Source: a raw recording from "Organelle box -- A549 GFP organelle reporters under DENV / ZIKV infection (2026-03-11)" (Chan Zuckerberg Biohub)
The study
Live human lung adenocarcinoma cells (A549), each well carrying one GFP-tagged organelle marker, were imaged in 3D on a spinning-disk confocal in two uninfected wells, one Dengue-virus well and one Zika-virus well. Filming began a few hours after virus was added to the infected wells; the dose is not given.

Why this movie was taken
It is one of 17 uninfected control fields for this marker (wells A5 and B5), here from well A5, for comparison with 9 Dengue and 9 Zika fields. Nobody chose it for what it shows. Left panel: GFP-tagged EDC4, a P-body marker, as a maximum projection that may not span the whole cell depth, reduced in size, gamma 0.7, fixed contrast; the brightest parts can saturate. Right panel: label-free phase of the same field, one plane, reconstructed from brightfield. There is no nuclear, membrane or infection channel. Scale 0.353 µm per pixel. Only 4 frames, at 0, 6, 12 and 18 h after the first, so cells can move, divide or detach unseen between frames. Bleaching, drift and focus are not corrected.

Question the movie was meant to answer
Without virus, how do the distribution and brightness of the EDC4 signal, and the number, shape and arrangement of the cells, compare across the 18 h?

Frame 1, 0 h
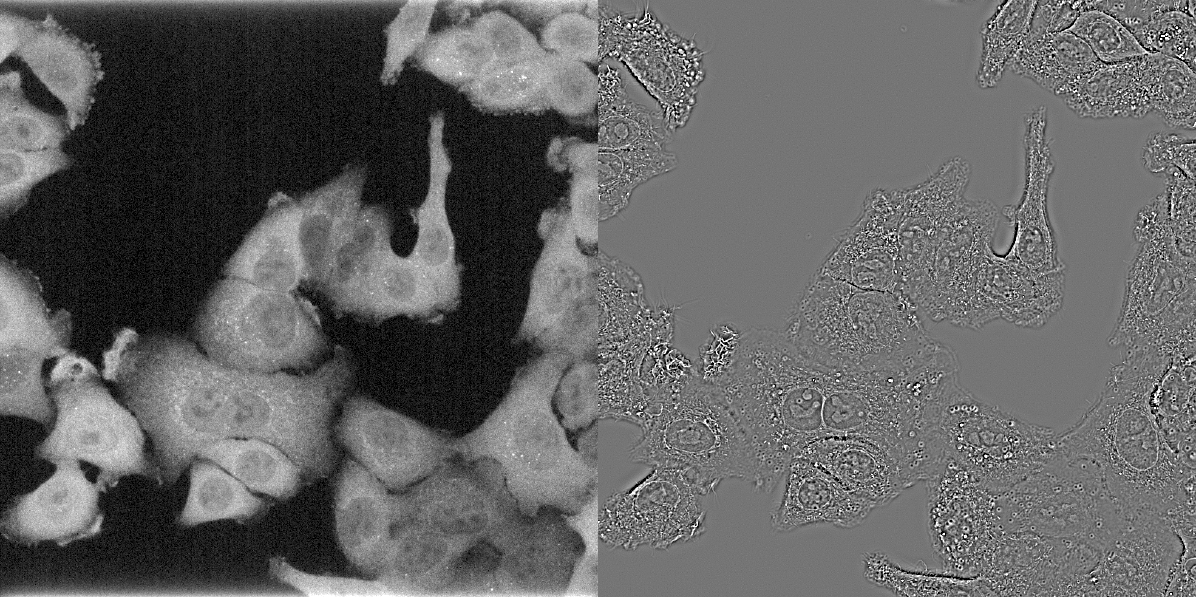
These A549 cells carry GFP-tagged EDC4, a scaffold of the mRNA decapping machinery. EDC4 is known to bring DCP1 and DCP2 together so that the 5' cap is removed and XRN1 can degrade the transcript. P-bodies are condensates in which these proteins gather with repressed mRNAs, exchanging molecules with a large soluble pool. Flaviviruses can interfere with XRN1 and P-body components in other work, so this uninfected field shows how much EDC4 and the cells vary on their own over 18 h.

At the start, most EDC4 is dispersed through the cytoplasm, and foci, probably P-bodies, stand out in only a few cells. In the upper-right island one cell has an unusually bright cluster beside or over its nucleus, and its neighbour has a few more. A large, flat central cell and the single-nucleus cell just above it both hold many fainter foci close to their nuclei, so condensation already differs between neighbours. Nuclei are dimmer than the cytoplasm but not empty; in a projection, cytoplasm above or below them may contribute. Diffuse brightness also varies, being lower in broad, flat cells, through thinness, lower expression or both.

The cells are attached and subconfluent, covering about half the field in islands with open substrate to spread into. One extends a process about 35 µm long and 5-6 µm wide into the gap, suggesting migration or a retracting tail. The large, flat cell seems to hold two adjoining nuclei with visible nucleoli, perhaps binucleate or two closely apposed cells. No mitotic figure is obvious.

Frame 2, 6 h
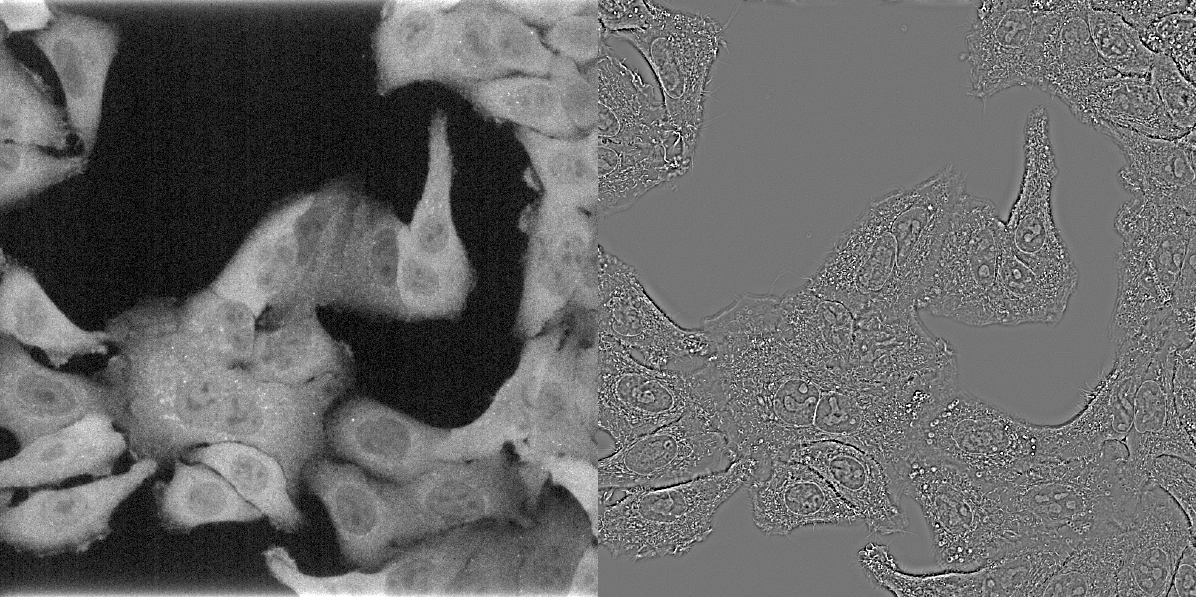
Over these six hours the cells mainly spread and rearrange, covering about 58% of the field instead of 50%. The lower-left cells lengthen, and their compact ruffled edges give way to tapered protrusions, consistent with actin and adhesion remodelling. The upper-right island advances into open substrate. The long process keeps its length and direction with its tip almost in place, which argues against a tail in rapid retraction; it broadens slightly instead.

The foci-rich cell above the paired nuclei has probably divided unseen: two smaller nuclei, separated by a cell boundary, now lie where one large nucleus was, and the neighbouring nuclei can all still be found, which makes an arrival less likely. The presumed daughters show fewer bright foci than that cell did. In other human cells P-bodies dissolve before mitosis and re-form during cytokinesis, with no memory of the mother's number (PMC3534667), so division could account for this loss. At the right of the gap, a large nucleus has likewise been replaced by two, more ambiguously.

EDC4 stays mostly diffuse. The bright cluster in the upper-right island has dwindled to a few foci, through dissolution, movement or focal depth. The paired nuclei of the large cell keep their surrounding foci, in slightly greater number and mostly on one side. With no virus present, this is baseline variation. Those two nuclei remain together without a visible boundary in the EDC4 signal, favouring a binucleate cell.

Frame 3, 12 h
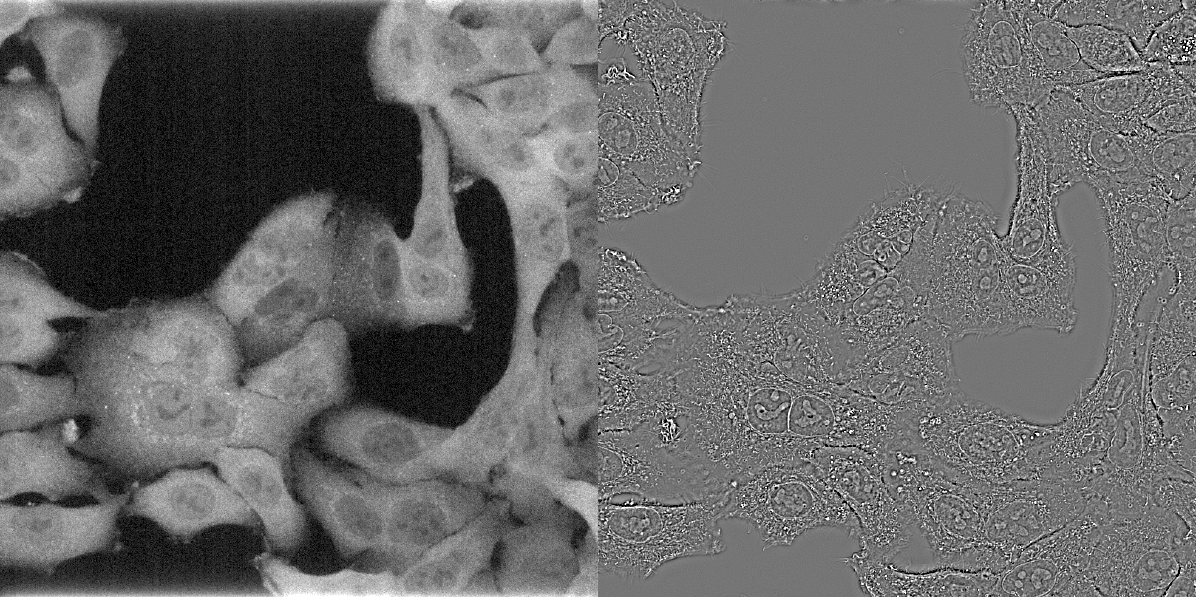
The cells are closing the gaps between islands. The long process now meets the upper-right island, mostly because the island spread down to it while its tip advanced only about 2 µm. Its shaft has broadened to 9-10 µm, so it behaves as an anchored protrusion that is spreading sideways. Contact does not prove that adherens junctions have formed.

In the central group, the bright cell had one oval nucleus and now holds two nuclear bodies, one deeply lobed and creased, with granular cytoplasm at opposite ends. An unseen mitosis with recently re-formed nuclei is the likeliest reading; a nucleus folded or fragmented without division is the alternative. A dim nucleus now lies below rather than beside this cell, suggesting cells slide past or over one another. The two presumed daughters above the paired nuclei have moved well apart, to about 40 µm between nuclei, as the dim cell's body occupies the space between them.

The large cell keeps its paired nuclei and about as many perinuclear foci as before, now on both sides of the pair. Persistence makes a momentary focal effect less likely, and probably reflects P-bodies maintained with repressed mRNA near these nuclei. Neighbours stay mostly diffuse, the presumed daughters have almost no bright foci, and the upper-right cluster is no longer evident. Dim cells remain beside bright ones, consistent with lasting differences in expression or thickness.

A compact bright body among the left-hand cells has the wrinkled phase texture of a ruffling cell margin; it is probably a folded or retracting lamella, though a dying cell's fragment is not excluded. No rounded mitotic cell is clear.

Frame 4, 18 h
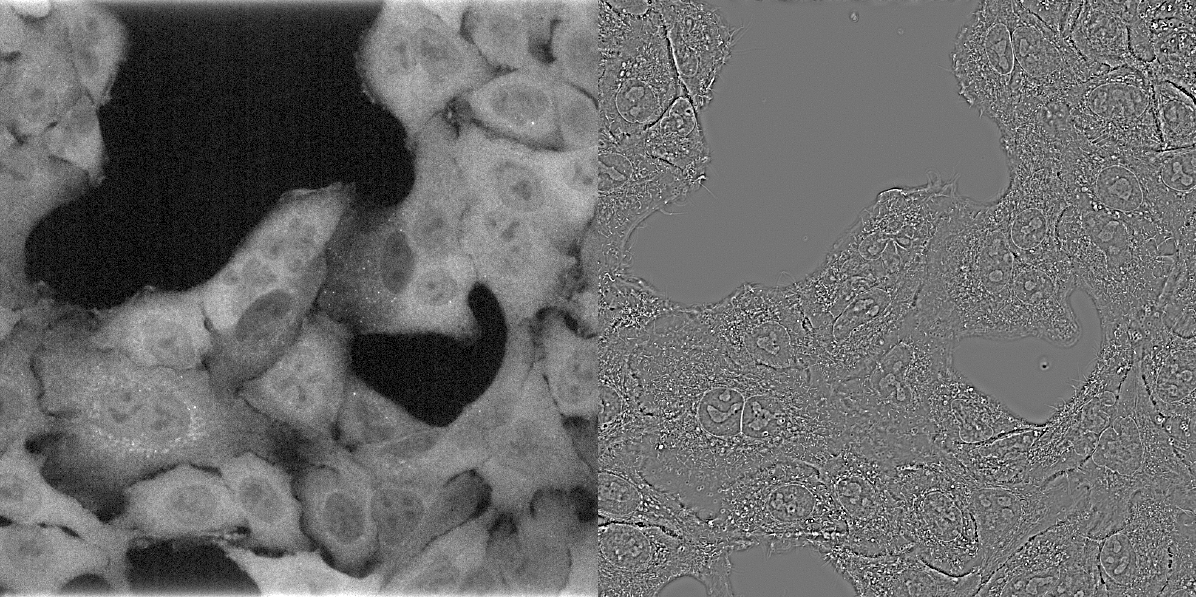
The cells keep closing the open substrate and now cover about 70% of the field. The process cell has flattened sideways to roughly 14 µm across the former shaft while right-hand cells spread up against it, so the process is no longer a separate strand. Together they fill the upper part of the enclosed gap, which shrinks by about 40% but remains a comma-shaped opening of some 1,700 µm². The upper-left and lower-left islands have also joined. Persistent protrusion at free edges, held back by contact with neighbours, probably drives this. No mitotic figure is visible in this frame.

The bright central cell still shows two nuclear bodies, one with creases radiating from a single point, so the altered nuclear form has lasted at least two frames and was not a passing squeeze. No boundary is clear between them, leaving a binucleate cell and two close daughters both possible.

EDC4 remains mostly diffuse, but the large cell still holds foci around its paired nuclei, now mainly in an arc along one side and below. The pair has stayed together for 18 h, supporting a binucleate cell. In the dim cell beside the former process, more distinct foci stand out than at 12 h. P-body visibility therefore does not simply follow total EDC4; mRNA repression state may matter, though low background and focal depth also help reveal foci. Uninfected cells thus vary widely from one to another.

The compact body on the left is no longer evident, perhaps because the ruffle flattened or, if it was a fragment, because it detached.

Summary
EDC4 is known to scaffold mRNA decapping, exchanging between a soluble pool and P-bodies, where repressed transcripts collect. In these uninfected A549 cells the soluble pool dominates throughout, and only a minority of cells show prominent foci. At 0 h the brightest cluster lies in the upper-right island; by 6 h only a few clustered foci remain there, and by 12 h no cluster is evident. The large cell with paired nuclei instead keeps perinuclear foci in all four frames, in similar number but shifting around the nuclei. The foci-rich cell above it probably divides between 0 and 6 h, and its presumed daughters lose nearly all bright foci by 12 h. This fits work in other human cells, where P-bodies dissolve before mitosis and daughters do not inherit the mother's number (PMC3534667).

Meanwhile, separate islands become a more continuous sheet. Cells lengthen and spread by 6 h, the upper-right island meets an anchored process at 12 h, and by 18 h that process has widened, right-hand cells have met it and the left-hand islands have joined. No mitosis was caught, but a bright central cell changes from one oval nucleus to two bodies, one deeply lobed, between 6 and 12 h, probably after another unseen division.

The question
The movie answers this partly. All four frames show mostly diffuse EDC4 with sparse foci that differ between cells and over time: persistent in the large cell, fading in the upper-right cluster and in the presumed daughters. Mean EDC4 brightness within cells falls by about 13% over 18 h, as it does by 8-15% in three other uninfected fields; bleaching, thinning and dilution were not separated, and the brightest foci also become fewer in all four fields. Cells become flatter and more connected, and coverage rises from about 50% to 58, 63 and 70%. Division probably adds cells, but entry from outside cannot be excluded as a further source. One field cannot set the control range; foci per cell should be measured across all 17.

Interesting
1. The large cell keeps perinuclear foci for 18 h while its nuclei stay paired, whereas the equally foci-rich single-nucleus neighbour loses them around a probable division. Not having divided, rather than binucleation itself, may preserve P-bodies. The persistence is fairly sure, the link a guess. Minute-scale imaging through mitosis with a DNA dye, a membrane dye and DCP1A, scored across many single- and double-nucleus cells, would test it.

2. Several nuclei carry EDC4 signal with darker patches that match nucleoli in phase. The dim cell beside the former process has a much darker nucleus, but relative to its own cytoplasm it is not emptier than a brighter neighbour's (roughly 0.8-0.9 in both), so nuclear signal may simply follow the cell's total. EDC4 has a functional nuclear localisation signal and a small fraction may be nuclear (PMC9987799). Confidence is moderate, because projection adds cytoplasmic signal. Single optical sections, a nuclear dye and endogenous EDC4 staining would test it.

3. The long process barely advances for 12 h but its shaft widens from about 6 to 7, 9.5 and then 14 µm, before merging with the neighbours that reached it. It may be an adhesion-anchored bridge that guides closure. The anchoring is likely, the guidance speculative. Minute-scale imaging with paxillin and E-cadherin markers, plus laser cutting, would test it.

